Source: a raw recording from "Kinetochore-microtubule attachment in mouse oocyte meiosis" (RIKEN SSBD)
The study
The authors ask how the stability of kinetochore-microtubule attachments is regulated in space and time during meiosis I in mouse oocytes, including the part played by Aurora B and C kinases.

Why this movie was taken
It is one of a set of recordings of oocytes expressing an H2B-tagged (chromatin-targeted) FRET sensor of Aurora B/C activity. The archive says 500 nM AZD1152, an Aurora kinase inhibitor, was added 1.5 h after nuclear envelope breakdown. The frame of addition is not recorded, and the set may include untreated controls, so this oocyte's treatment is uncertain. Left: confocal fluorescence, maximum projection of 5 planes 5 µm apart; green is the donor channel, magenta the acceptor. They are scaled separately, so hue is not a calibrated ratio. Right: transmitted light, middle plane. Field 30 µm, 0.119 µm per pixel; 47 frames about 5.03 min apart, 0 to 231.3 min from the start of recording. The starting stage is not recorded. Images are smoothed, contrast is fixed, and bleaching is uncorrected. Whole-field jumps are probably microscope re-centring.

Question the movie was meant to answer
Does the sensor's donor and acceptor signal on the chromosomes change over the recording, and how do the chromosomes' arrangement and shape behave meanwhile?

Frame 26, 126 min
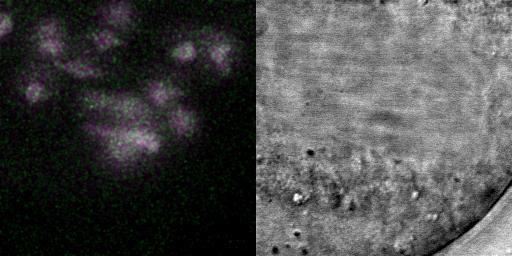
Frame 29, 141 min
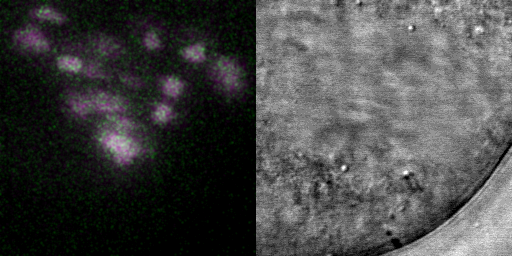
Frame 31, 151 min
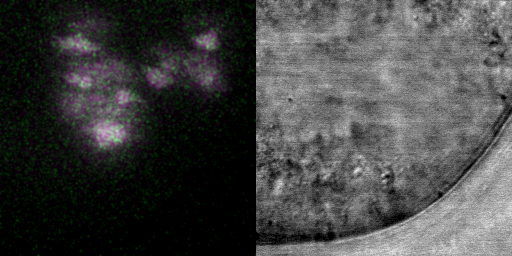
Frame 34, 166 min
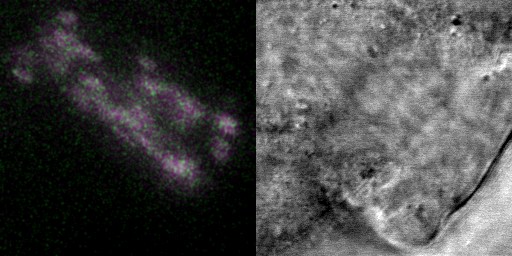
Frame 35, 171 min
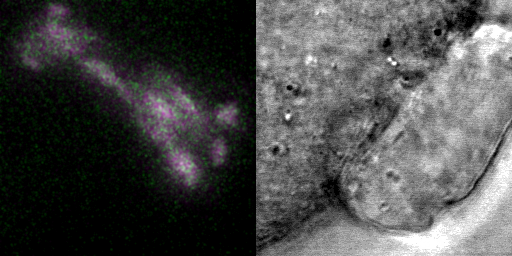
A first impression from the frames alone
Division starts from scattered bivalents with no metaphase plate. Seen: bivalents are still spread over about 27 µm at 141 min. Within about 20-25 min the cortex indents and bulges and chromatin is drawn out toward the bulge. No plate appears in any frame. Established: misaligned or unattached bivalents can sustain the checkpoint, and Aurora inhibition can bypass it. Inference: anaphase was triggered without alignment, probably early in meiosis I, though the starting stage is not recorded. Whether it was a true anaphase with cohesin cleavage is unknown.

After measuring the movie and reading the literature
Egg cell divides without lining up its chromosomes
A mouse egg cell starts to push out a polar body while its chromosomes are still scattered, as do 2 of the 3 other recordings opened; this resembles what is already published for eggs with Aurora B/C blocked, although no record shows that this egg received the drug.

What cannot be tested comes first. Treatment of this file, checkpoint state, cohesin cleavage, spindle and starting stage are unrecorded, and none of the four oocytes is a known control. The observation stands; its cause is inferred.

Bulging of the cortex from scattered bivalents is clear in 3 of 4 oocytes. In the main movie chromosomes span 27.9 µm at 141 min, with a narrowest 90% width of 13.6 µm. The same measure reads 3.8-3.9 µm on a dense rod in L25, so a thin side-on bar would have been found; no true plate is available for calibration. At 13.6 x 22 µm and irregular, a face-on plate is unlikely. The cortex is smooth at 151-156 min, deforms at 161 min and bulges strongly at 166-176 min, with chromatin drawn into strands. L25 and L21 also bulge from scatter. L23 starts from an end-on ring and cannot be scored.

Several measurements limit the claim. The set contracts to 21 µm before the visible bulge, so division does not begin at the widest scatter. Signal falls 2-6% meanwhile, so some chromatin may have left the imaged depth. With 5-min frames and 5-µm planes, a brief loose alignment is possible.

Division does not produce lasting wide separation in the 3 oocytes followed long enough; L21 ends too soon. In the main movie two masses part to 19.5 µm and later lie 4.8 µm apart, with no bulge in the middle plane. L23's masses stay distinct but close as its bulge disappears. Polar body retraction is likely, but rotation of the axis could mimic it in a projection.

Aurora B/C inhibition, with checkpoint bypass and failed cytokinesis, fits best (about 75%). The argument is the archive's drug note and likeness to print. The channel ratio gives no support: it drifts without a step. Light damage, sensor overexpression or spontaneous error remain. Stretched chromatin may be undisjoined bivalents, so true anaphase is not shown, nor is 'early'.

The nearest paper opened, PMC3937256, describes misalignment, checkpoint bypass by an Aurora inhibitor, and polar bodies that form and retract, and compares the retraction with AZD1152. PMC4534787 lists misalignment, premature segregation and cytokinesis failure. The source paper was not available; its abstract does not report this, though its text may. What is left is the contraction before the bulge: 3 of 4 oocytes, uncontrolled, and partly explicable by projection. Interest is low.

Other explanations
1. Poor health, light damage or sensor overexpression, alone or contributing: about 12%. For: all 4 oocytes share the conditions, and there is no known control. Against: coordinated bulging and likeness to the inhibitor phenotype. Not testable here.
2. Untreated oocyte with spontaneous error: about 8%. For: treatment of this file is not recorded. Against: no plate in main and the same scattered start in 3 of 4.
3. Plate present but missed: about 5% for main (brief alignment during the 146-156 min contraction, or chromatin outside the imaged depth). Against: 13.6 x 22 µm scatter at 141 min and separate bodies at 146-151 min. For L23 it stays open.
4. Cortical bulging without cohesin cleavage: not exclusive of the best explanation; about 25% for main, higher for L21 and L25, where chromatin does not visibly part. Main's 19.5 µm separation argues for anaphase-like pulling but not for disjunction.
5. Axis rotation rather than retraction, for the late approach of the masses only: about 20%. Against: the bulge vanishes from the plane in main and L23 together with the approach, and in L25 the chromatin ends as one mass.

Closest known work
PMC3937256 (opened): nearest. Dominant-negative AURKC oocytes have misaligned chromosomes, begin to extrude polar bodies, fail cytokinesis and retract them; the text likens this to oocytes in ZM447439 and AZD1152, and states that 10 µM ZM447439 bypasses the checkpoint. Same: misalignment, bypass, retraction, same drug named. Differs: other perturbation; in the passages read, no measurement of chromatin span up to the bulge. Left as new: only the minute-by-minute span and the contraction before the visible bulge.
PMC4534787 (opened): review; Aurora-C kinase-dead gives misalignment, premature chromosome segregation and cytokinesis failure, partly reproduced by high-dose ZM447439 and AZD1152.
PMC5665484 (opened): ZM447439 removes Mad1 from oocyte kinetochores within 5 min, after DNA damage. Supports the mechanism, different trigger.
PMC11461192 (opened): AURKC alone can drive polar body extrusion with severe misalignment. Genetic.
PMC4542505 (opened): review; AURKB maintains the checkpoint.
PMC3220673 (abstract only): a single bivalent can inhibit polar body extrusion; the normal contrast.
PMC4614028, PMC5342138 (abstracts only): Zwint-1 or Spc24 loss gives misalignment with accelerated meiosis I.

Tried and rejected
- Sensor ratio as proof of treatment: drift without a step, display-scaled; counts as no support.
- Span alone as a plate test: affected by projection and field edges; replaced by minimum width, checked on L25's rod.
- L25's rod as a metaphase plate: it is seen with the bulge already present and then shortens to a ball.
- L23 as a repeat: end-on ring, cannot be scored.
- 'All four oocytes fail': narrowed, because L21 is followed only about 25 min after its bulge.
- 'Retraction shown': narrowed to likely, since projection and a single transmitted plane cannot exclude rotation.
- Contraction as a general step: 3 of 4 only, with signal loss in main.
- Two-mass separation before frame 35: no valley between masses yet.

